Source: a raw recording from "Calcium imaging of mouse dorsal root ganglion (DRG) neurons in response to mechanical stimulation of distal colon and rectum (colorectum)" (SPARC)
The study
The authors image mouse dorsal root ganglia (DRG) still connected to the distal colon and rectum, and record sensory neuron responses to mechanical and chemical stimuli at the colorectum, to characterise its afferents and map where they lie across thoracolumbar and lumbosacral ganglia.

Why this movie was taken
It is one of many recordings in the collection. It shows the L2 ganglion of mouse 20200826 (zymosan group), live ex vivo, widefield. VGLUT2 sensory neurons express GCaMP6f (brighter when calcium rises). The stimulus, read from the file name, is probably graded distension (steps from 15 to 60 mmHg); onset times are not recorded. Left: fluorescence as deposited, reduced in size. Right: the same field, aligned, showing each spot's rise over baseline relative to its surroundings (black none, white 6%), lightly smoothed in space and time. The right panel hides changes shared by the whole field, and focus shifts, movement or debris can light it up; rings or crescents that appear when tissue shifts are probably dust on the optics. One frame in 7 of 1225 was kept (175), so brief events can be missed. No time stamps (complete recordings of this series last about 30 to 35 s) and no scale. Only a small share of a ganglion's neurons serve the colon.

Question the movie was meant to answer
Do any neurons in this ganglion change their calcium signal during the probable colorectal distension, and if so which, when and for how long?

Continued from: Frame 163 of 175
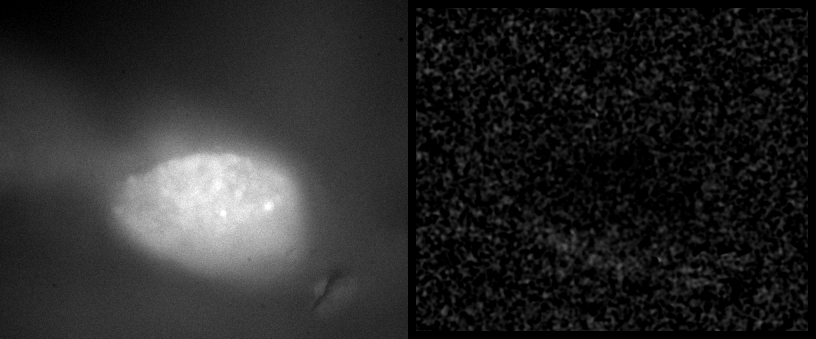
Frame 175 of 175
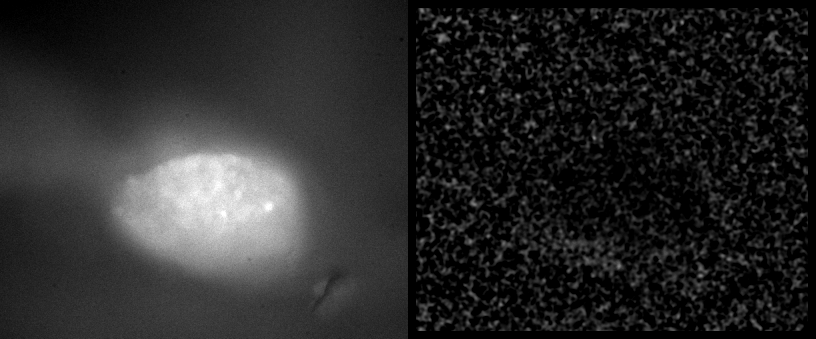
The ganglion ends the recording nearly still, with its long margin slowly regaining focus, and no neuron shows a response of its own. The band inside the margin persists from frame 163 to 175, and a weak edge signal at the blunt end around frames 169 to 173 suggests only a minor further shift. The stronger speckle at frame 175 covers empty field as well as tissue, so it is probably noise from smoothing at the end of the record, not a burst of firing.

Over the whole movie, four pulls toward the narrow end began near frames 8, 41, 73 and 106, each lasting about 5 s if the recording lasts 35 s, with the long margin defocusing more in each later one. This matches the published 5 s pressure steps (PMC6513768) and recurs in other distension recordings, so the movements probably mark the steps themselves. The one candidate soma, near the narrow end at frame 97, appeared as tissue slid back and did not persist. The bright somata stayed flat in all four holds. Colonic afferents in view may be absent, out of focus or too weakly active to detect, and one recording cannot show any effect of zymosan.

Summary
L2 sensory neurons link the colorectum to the spinal cord. In colonic afferents, gut stretch opens mechanically gated channels, spikes travel to the soma, and calcium entry there brightens GCaMP6f. Few L2 neurons serve the colon, so a response should appear as scattered, soma-sized rises.

No such response persisted. Instead, the ganglion was pulled four times toward its narrow end, where a nerve or root trunk joins it: at about frames 8 to 32, 41 to 64, 73 to 97 and 106 to 129, each about 5 s if the recording lasts 35 s. The last three slides were about 0.4%, 0.7% and 0.9% of the ganglion's length. Its long margin lost focus more with each later pull, dimming by about 4%, 7% and 13% during the last three holds. Ganglia in other distension recordings of this series move on the same schedule, a mucosal-flow recording does not, and the published protocol uses 5 s steps (PMC6513768). These pulls therefore probably mark the four pressure steps. The ganglion then crept toward its blunt end, its edges rocked briefly at 138 to 144, the whole field brightened, and it lay almost still to frame 175.

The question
I identified no neuron that changed its calcium signal during the probable distension, so there is no responder, onset or duration to report. Forty-three somata or bright spots, followed after correcting for movement, showed no rise during any of the four holds. The same test recovered most artificial 5% rises added to these traces, about 70% of 3% rises and a third of 2% rises. In another ganglion, a compact soma brightened twice by about 3% during the probable fourth step, so such responses can be seen in this series. Frames 131 to 133 showed no cell-sized glow as the suppressed strip refilled. The soma-sized rise at frame 97 peaked as tissue slid back, was almost gone by 98 and is probably misregistration. Responses that were weak, brief, out of focus or hidden in the defocused margin (especially frames 73 to 96 and 106 to 129) remain possible. The step pressures are inferred from order, not recorded.

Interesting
1. The ganglion itself reports the stimulus. Its displacement repeats on a regular schedule shared across recordings, so the distending colon probably tugs it through the nerve. The timing is firm; the pressure at each step and the mechanical link are inferred. Logging pressure with the images, then repeating with the nerve slackened or smooth muscle relaxed, would test this.

2. The third pull began with the long margin sinking out of focus before the somata slid, whereas in the fourth both happened together. Movements inside the holds (frames 16 to 18, 84 to 85) may be gut contractions riding on the pressure. Confidence is low to moderate. Filming the colon, with fast volumetric imaging of a calcium-independent marker in the ganglion, would separate tilt, slide and contraction.

3. A few somata stayed bright without separate rises. They may hold more indicator or resting calcium, or simply lie in focus. Two are often saturated in the fluorescence view, so their steadiness rests mainly on the rise-over-baseline view. Ratiometric or lifetime calcium imaging, depolarisation with potassium and retrograde labelling from the colon would distinguish these and show whether they are colonic.

